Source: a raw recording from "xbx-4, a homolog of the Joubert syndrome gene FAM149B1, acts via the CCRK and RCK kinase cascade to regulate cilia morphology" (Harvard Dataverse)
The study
The authors film GFP-tagged XBX-4, the worm homolog of the Joubert syndrome protein FAM149B1, in sensory cilia of live C. elegans, wild type or dyf-18 mutant (DYF-18 is the worm's CCRK kinase). The deposit holds movies of amphid, phasmid and AWA cilia, with kymographs and particle velocities.

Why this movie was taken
It is one of many recordings made to look for XBX-4 particle movement and, where possible, measure it by kymograph. All recordings were deposited, including ones filed as not moving or discarded, so movement should not be assumed. This one shows the tail of a dyf-18 mutant, imaged at the phasmid cilia. Grey is XBX-4::GFP, from the xbx-4 promoter (promoter and tag order inferred from the file name); dendrites and tissue autofluorescence may also appear. One channel (488 nm), single plane, 512 x 512 px, 0.133 µm per pixel; 337 frames, 0.301 s apart, 0 to 101.1 s. No stimulus is recorded; age, immobilisation and orientation are unknown. Lightly smoothed, fixed contrast, gamma 0.5; bright spots may clip, and there is no bleach correction. The stack was probably motion-aligned, so shifting black edges and whole-image jumps or rotations can be artefacts.

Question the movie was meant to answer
Where is XBX-4::GFP in the phasmid cilia of a dyf-18 mutant, and does any of it move along them during the recording?

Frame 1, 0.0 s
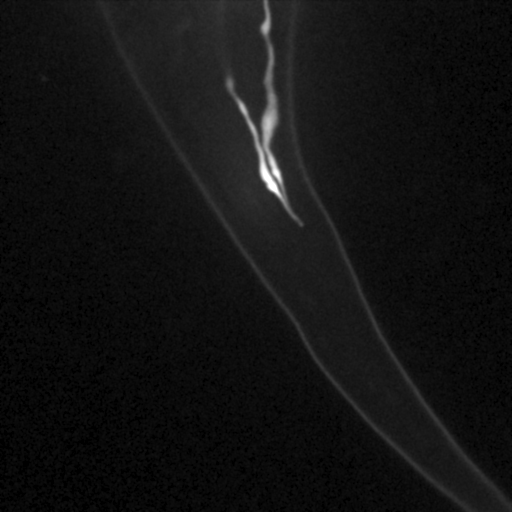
The scene is the tail of a dyf-18 mutant worm, where the phasmid neurons PHA and PHB send dendrites backward toward a pore in the cuticle. Each dendrite normally ends in one sensory cilium that samples chemicals outside. Cilia make no protein of their own, so kinesins (kinesin-II and OSM-3) carry intraflagellar transport (IFT) trains from base to tip, and dynein returns them. In other work, the CCRK kinase DYF-18 acts with the kinase DYF-5 to control ciliary length and IFT motor behaviour, and human FAM149B1 has been tied to the same pathway. The recording tests where XBX-4 sits without DYF-18, and whether any of it travels along the cilium like cargo.

At the start, XBX-4::GFP fills two dendrites that converge and run side by side. Both swell and reach their strongest signal there, probably the ciliary bases and proximal cilia, though no base marker confirms this. Beyond, a fainter process tapers about 5 µm toward the tail tip, likely the two cilia bundled, so some XBX-4 enters without DYF-18. The bright swellings may reflect accumulation or simply more cytoplasm, and clipping hides their detail. The broad dendritic bulge beforehand could be mutant or individual variation. One frame cannot reveal transport.

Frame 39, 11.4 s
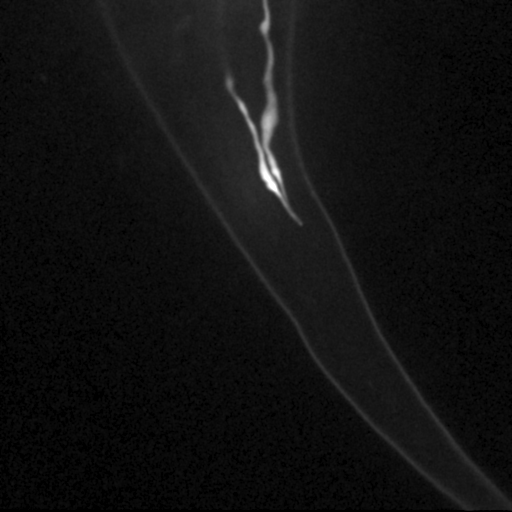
XBX-4 keeps the same overall distribution over these 11 s: strongest in the paired swellings, weaker in the dendrites, and weakest in the tapering process, whose tip stays in place. Against that standing pattern, one very faint enrichment, only a few percent above its surroundings, seems to creep tipward from about 4 s along the cilium leaving the dimmer swelling, at roughly 0.1 µm/s. It is too faint to accept alone. It would also be slow: in wild-type worm cilia, IFT trains run at about 0.75 µm/s in the middle segment and 1.2 µm/s in the distal segment [PMC3112216]. Such a train would cross these 5 µm in about 4 to 7 s; none is distinguishable, though a dim one could hide in the smooth signal.

The stable background suggests that most visible XBX-4 is either held in place or exchanging evenly by diffusion, which would look the same here. The dendritic bulge also keeps its form, so it is a standing enlargement rather than a packet travelling toward the cilium. The neurons dim slightly together, more likely from bleaching than from XBX-4 leaving the ciliary bases.

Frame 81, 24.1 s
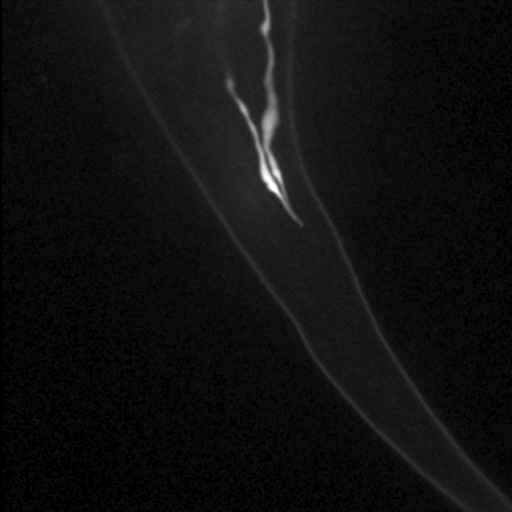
The phasmid neurons keep most XBX-4 in the same places through 24 s: densest in the paired swellings, weaker along the dendrites and weakest in the tapering process, which neither lengthens nor shortens. The faint enrichment in the cilium leaving the dimmer swelling appears to continue tipward at about 0.1 µm/s, reaching where the two cilia come together. Only a few percent of the local XBX-4 signal takes part, so slow tipward movement is possible here but not secure. No returning spot and no spot at full IFT speed can be followed, and the dendritic beads do not advance.

The steady gradient need not mean that the remaining XBX-4 is bound. A freely diffusing protein could spread through 5 µm within seconds, and a thin cilium would still look dimmer than a swollen base because it holds less cytoplasm. Binding at the base would give a similar picture; photobleaching recovery could separate the two. The whole neuron again dims slightly, with no gain in the cilia, which favours bleaching over redistribution.

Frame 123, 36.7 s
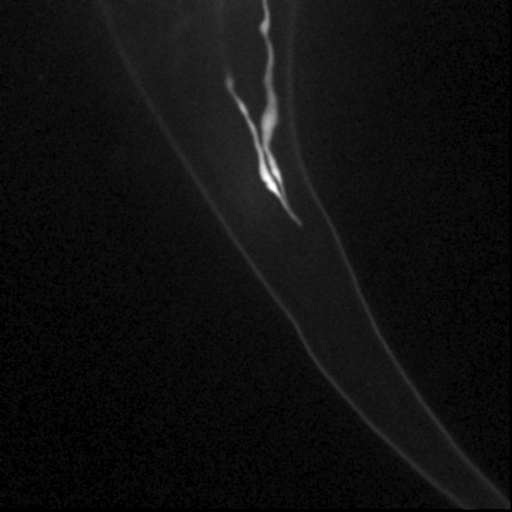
The phasmid neurons now show a clearer slow movement of XBX-4: from about 27 to 36 s a small enrichment leaves the dimmer swelling and moves about 1.5 µm tipward along its cilium at roughly 0.17 µm/s. It is about 5% above its surroundings, so it is a minor ripple on a large standing pool. One-way travel over this distance is unlike diffusion, which would spread the excess both ways. Its speed is well below normal IFT, so slowed or frequently pausing motors, or XBX-4 riding only intermittently, are possible explanations. The process keeps its length and the dendritic beads and bulge stay put.

Near 26 s the ciliary process dims by about 14% within about a second, while the dendrites brighten slightly. Such opposite, sudden changes fit a small focus shift rather than XBX-4 leaving the cilium.

As the swellings fade, clipping eases, and the brighter one shows two neighbouring maxima about 1.3 µm apart. They probably mark local widenings or sites where XBX-4 is concentrated near the ciliary base; without a transition-zone or IFT marker, neither can be assigned to a compartment. The spot in the partner swelling stays as distinct as before while it dims.

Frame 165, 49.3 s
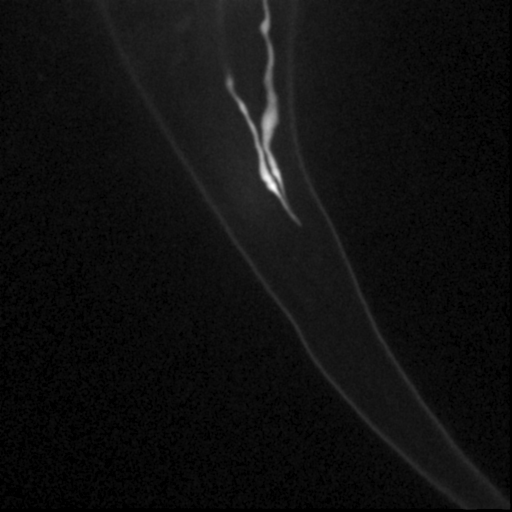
The phasmid neurons change brightness abruptly at about 42 s without moving their XBX-4. Within about 0.6 s the dendritic bulge brightens by roughly a quarter, while the ciliary process dims by a similar fraction. XBX-4 could not leave several micrometres of cilium and refill a dendritic bulge so fast, and the structures keep their places, so the worm or objective has shifted in depth and different parts of the neurons are now in focus. The partner swelling's small spot becomes less distinct at the same moment, for the same reason.

The shift, added to bleaching, also ends most of the clipping. In the brighter swelling the maximum nearer the cilia now stands out over its neighbour and holds its place, about 1.3 µm away. It is therefore a persistent XBX-4 pool or a local widening, although individual molecules could still exchange through it.

No enrichment can be followed with confidence across the focus change, so this interval neither supports nor rules out slow tipward movement. The ciliary tip stays where it was, so the process has not shortened. Any comparison of cilium with dendrite brightness across 42 s would mislead.

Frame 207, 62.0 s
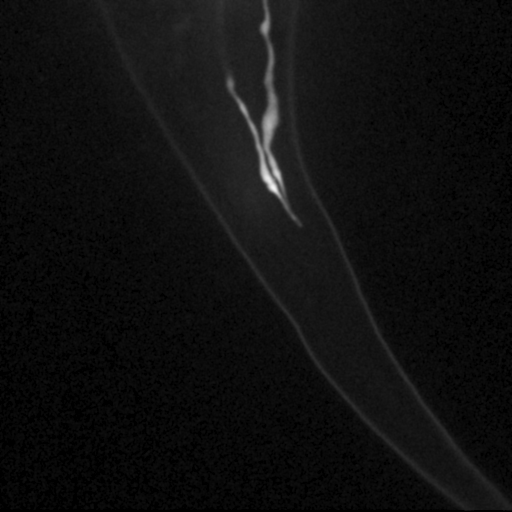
The phasmid cilia now carry several XBX-4 enrichments tipward, slowly and one way. One moves about 2.3 µm along the cilium leaving the dimmer swelling between 48 and 62 s, at about 0.18 µm/s. Another moves at about 0.12 µm/s along the shared distal process from about 54 s. A third starts up the partner cilium at about 56 s. The unevenness near the process's far end at 62.0 s is the second of these approaching the tip, so it is XBX-4 in motion rather than noise. Each is only about 4 to 7% brighter than its surroundings, and none returns toward the base.

The speed is roughly a fifth of typical middle-segment IFT, about 0.75 µm/s [PMC3112216]. Slowed or pausing motors, or XBX-4 that is repeatedly dropped and picked up, could produce it; no motor is labelled, so the carrier is a guess. Most XBX-4 stays in the standing pattern, with the maxima near the ciliary base, the bulge and the beads in place.

The dendrites fade further while the ciliary process holds its brightness. Tipward supply could offset bleaching there, but slow focus drift could do the same. The narrower dendrite blurs at its far end, probably because it leaves the focal plane.

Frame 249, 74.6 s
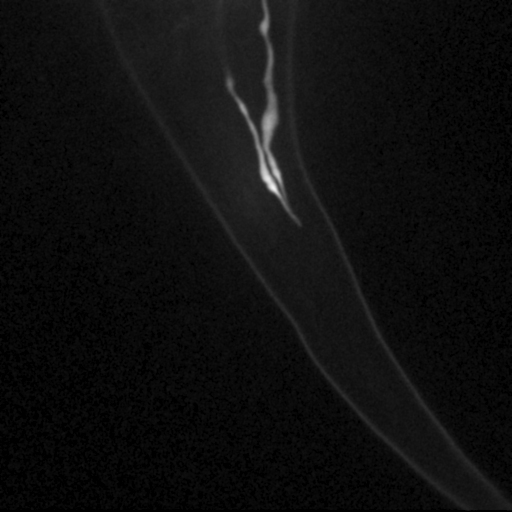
The phasmid cilia keep moving faint XBX-4 enrichments toward the tip. The one near the far end at 62.0 s advances to within about 1 µm of the tip by about 70 s, then can no longer be separated from the process. It may have dispersed or released its XBX-4 at the end; no spot comes back along the cilium, although a return carrying fewer molecules would be missed. Behind it, another enrichment continues along the partner cilium toward the place where the two cilia join, at about 0.15 µm/s.

The two maxima near the brighter ciliary base remain separate and in place, and the spot in the partner swelling is as distinct as before. These persistent pools or widenings contrast with the moving fraction, so most XBX-4 near the base is not seen to travel, although molecules may exchange.

The process still keeps its length, but this says little about DYF-18's role in length control: cilia usually lengthen or shorten over minutes to hours, so even a cilium of abnormal length would probably look stable over 75 s.

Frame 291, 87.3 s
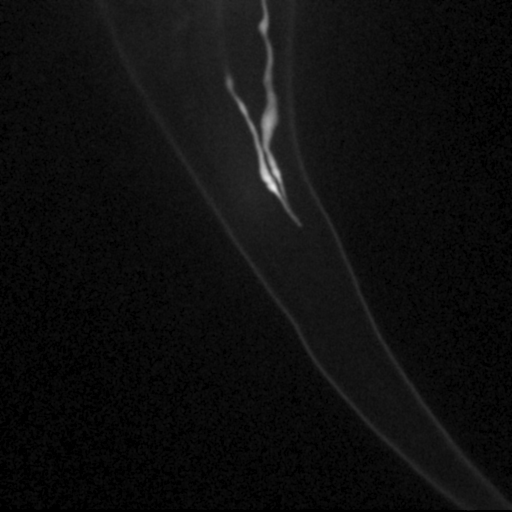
The phasmid cilia show XBX-4 moving tipward again. An enrichment in the partner cilium advances at about 0.15 µm/s and by about 84 s has reached the point where the two cilia run together. From about 80 s a new one leaves the dimmer swelling on the same slow, outward path. Successive starts from one base suggest repeated loading rather than a single passing event. None travels back toward the base, so any return is too dim or too dispersed to see.

The standing pattern stays otherwise unchanged: the process keeps its length, and the beads and the dendritic bulge hold their places. The two maxima near the brighter ciliary base stay separate throughout, as does the small spot in the partner swelling. Their persistence supports fixed pools or local widenings, with individual molecules still free to exchange.

The swellings and dendrites go on fading while the ciliary process stays nearly level. That fits a cilium still supplied with unbleached XBX-4, but slow focus drift could produce the same difference, and photobleaching recovery would be needed to tell.

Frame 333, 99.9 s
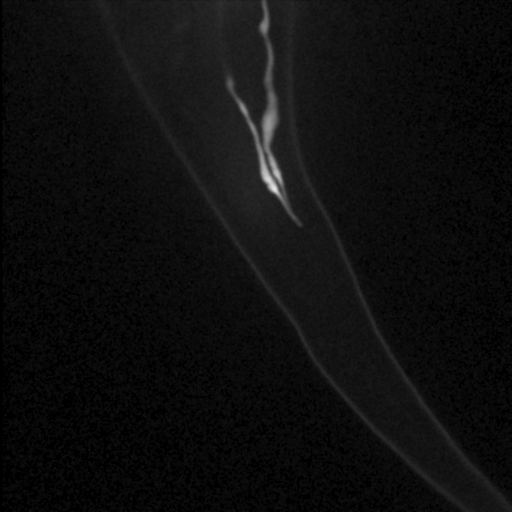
The phasmid cilium leaving the dimmer swelling carries an XBX-4 enrichment farther tipward, at about 0.12 µm/s, until it fades into the process at about 97 s. It had covered about 2 µm since leaving the swelling, at a contrast of roughly 7%, and nothing is seen coming back. The maxima near the brighter ciliary base and the small spot in the partner swelling stay distinct and in place while dimming, so they are persistent pools or widenings rather than cargo passing through.

So in this dyf-18 mutant XBX-4 is found in the dendrites, is brightest around the probable ciliary bases and reaches weakly along the cilia, where a small part of it moves slowly outward. The large standing pool can be explained by diffusion, with or without retention at the base, but the repeated one-way travel cannot. DYF-18 is therefore not strictly required for outward movement of XBX-4. IFT may carry it, slowed or intermittently, but no IFT protein is labelled. The two cilia overlap distally, so movement near the tip cannot be assigned to one neuron.

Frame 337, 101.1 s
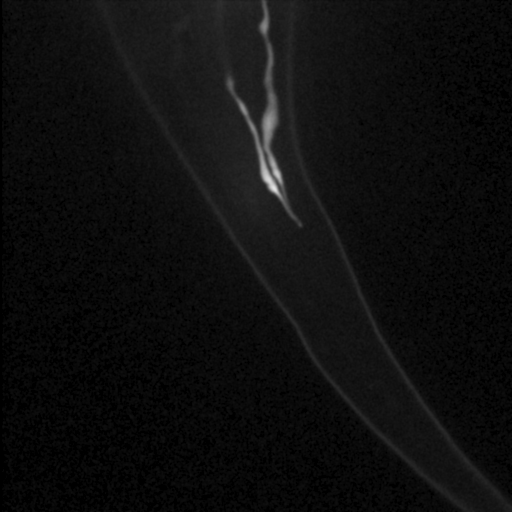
The phasmid neurons do not visibly redistribute XBX-4 in the last 1.2 s: the paired swellings, dendritic bulge and tapering ciliary process keep their places and relative brightness to the end of the recording. The slow tipward movement seen earlier cannot be tested in so short a time, because at about 0.15 µm/s an enrichment would advance less than 0.2 µm, below what the image can resolve. A faster train at typical wild-type IFT speed would cover roughly 0.9 to 1.5 µm, and none is seen stepping along the process in either direction.

The window is shorter than a full run along the cilium and could fall between infrequent trains, and trains carrying only a few XBX-4 molecules could be lost against the diffuse signal. It therefore adds only that no strong, fast-moving XBX-4 packet is present at the end. XBX-4 reaches the probable cilia without DYF-18, but one mutant worm cannot show whether DYF-18 normally affects its amount or its speed there.

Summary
The phasmid neurons PHA and PHB extend dendrites into the worm's tail, each normally ending in a sensory cilium. Cilia import their protein, and IFT motors can carry cargo along them. Without DYF-18, XBX-4 fills both dendrites and is brightest in the paired swellings, probably the ciliary bases and proximal cilia. It continues weakly for about 5 µm along the tapering cilia, which stay separate at first and merge over the last 3 µm or so.

Most XBX-4 holds this arrangement from 0 to 101.1 s: the process keeps its length, and the dendritic beads, bulge and two maxima in the brighter swelling stay in place. On top of this, faint enrichments, about 3 to 7% above their surroundings, move one way toward the tip at 0.12 to 0.18 µm/s. They are doubtful before 25 s, clearer from 27 to 36 s, and repeated from 48 to 97 s. Sudden focus shifts near 26 s and, more strongly, at 42 s brighten the dendrites and dim the cilia without moving XBX-4. Bleaching explains most other dimming, but after 42 s the process stays nearly level while swellings and dendrites fade, from continued supply or focus drift. Diffusion, with or without retention, could maintain the standing pool; it does not explain repeated one-way travel.

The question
The movie largely answers this. XBX-4 is in the dendrites, strongest at the probable ciliary bases and weak in the probable cilia, throughout 0.0 to 101.1 s; no base or cilium marker confirms those compartments. Some of it does move along the cilia, slowly and toward the tip. The movement appears in both odd and even frames and is absent from the body wall and background. No return movement is detected, and no spot at the usual IFT speeds of about 0.75 to 1.2 µm/s [PMC3112216]; a steady stream of fast spots about 15% above their surroundings should have shown, but fainter or rarer ones would not. Wild-type worms from the same dataset also show tipward XBX-4 movement, clearest at about 0.4 to 0.5 µm/s in one of two animals. Another dyf-18 worm showed about 0.25 to 0.3 µm/s, and two more showed none that could be measured. So DYF-18 is not strictly required for movement. Slower travel without it is possible, but too few worms were compared to say so.

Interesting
1. XBX-4 moves at roughly a fifth of normal middle-segment IFT speed. Motors may be slowed, since loss of the related kinase DYF-5 reduces kinesin-2 speed (work cited in PMC9391949), or XBX-4 may ride trains only intermittently. Kinesin-II is also slow, about 0.1 to 0.35 µm/s, while crossing the transition zone [PMC11043347], but these runs extend farther. Confidence is high in slow tipward movement and low in its carrier. Filming XBX-4 with an IFT protein in both genotypes would test it.

2. The slimmer dendrite may also carry a faint XBX-4 movement toward its cilium after 42 s, at about 0.15 to 0.2 µm/s. Confidence is low to moderate, because earlier the same dendrite gives a mixed signal. Bleaching the swelling and watching for entry from the dendrite would help.

3. The neuron with the bulged dendrite has the dimmer swelling, while its slimmer partner has the brighter one with two fixed maxima about 1.3 to 1.5 µm apart. This could reflect PHA/PHB differences, protein held up before the base, separate periciliary and ciliary pools, or only shape and focus. The asymmetry is clear here; its cause is a guess. Neuron-specific, transition-zone and cytosolic volume markers across many worms would test it.

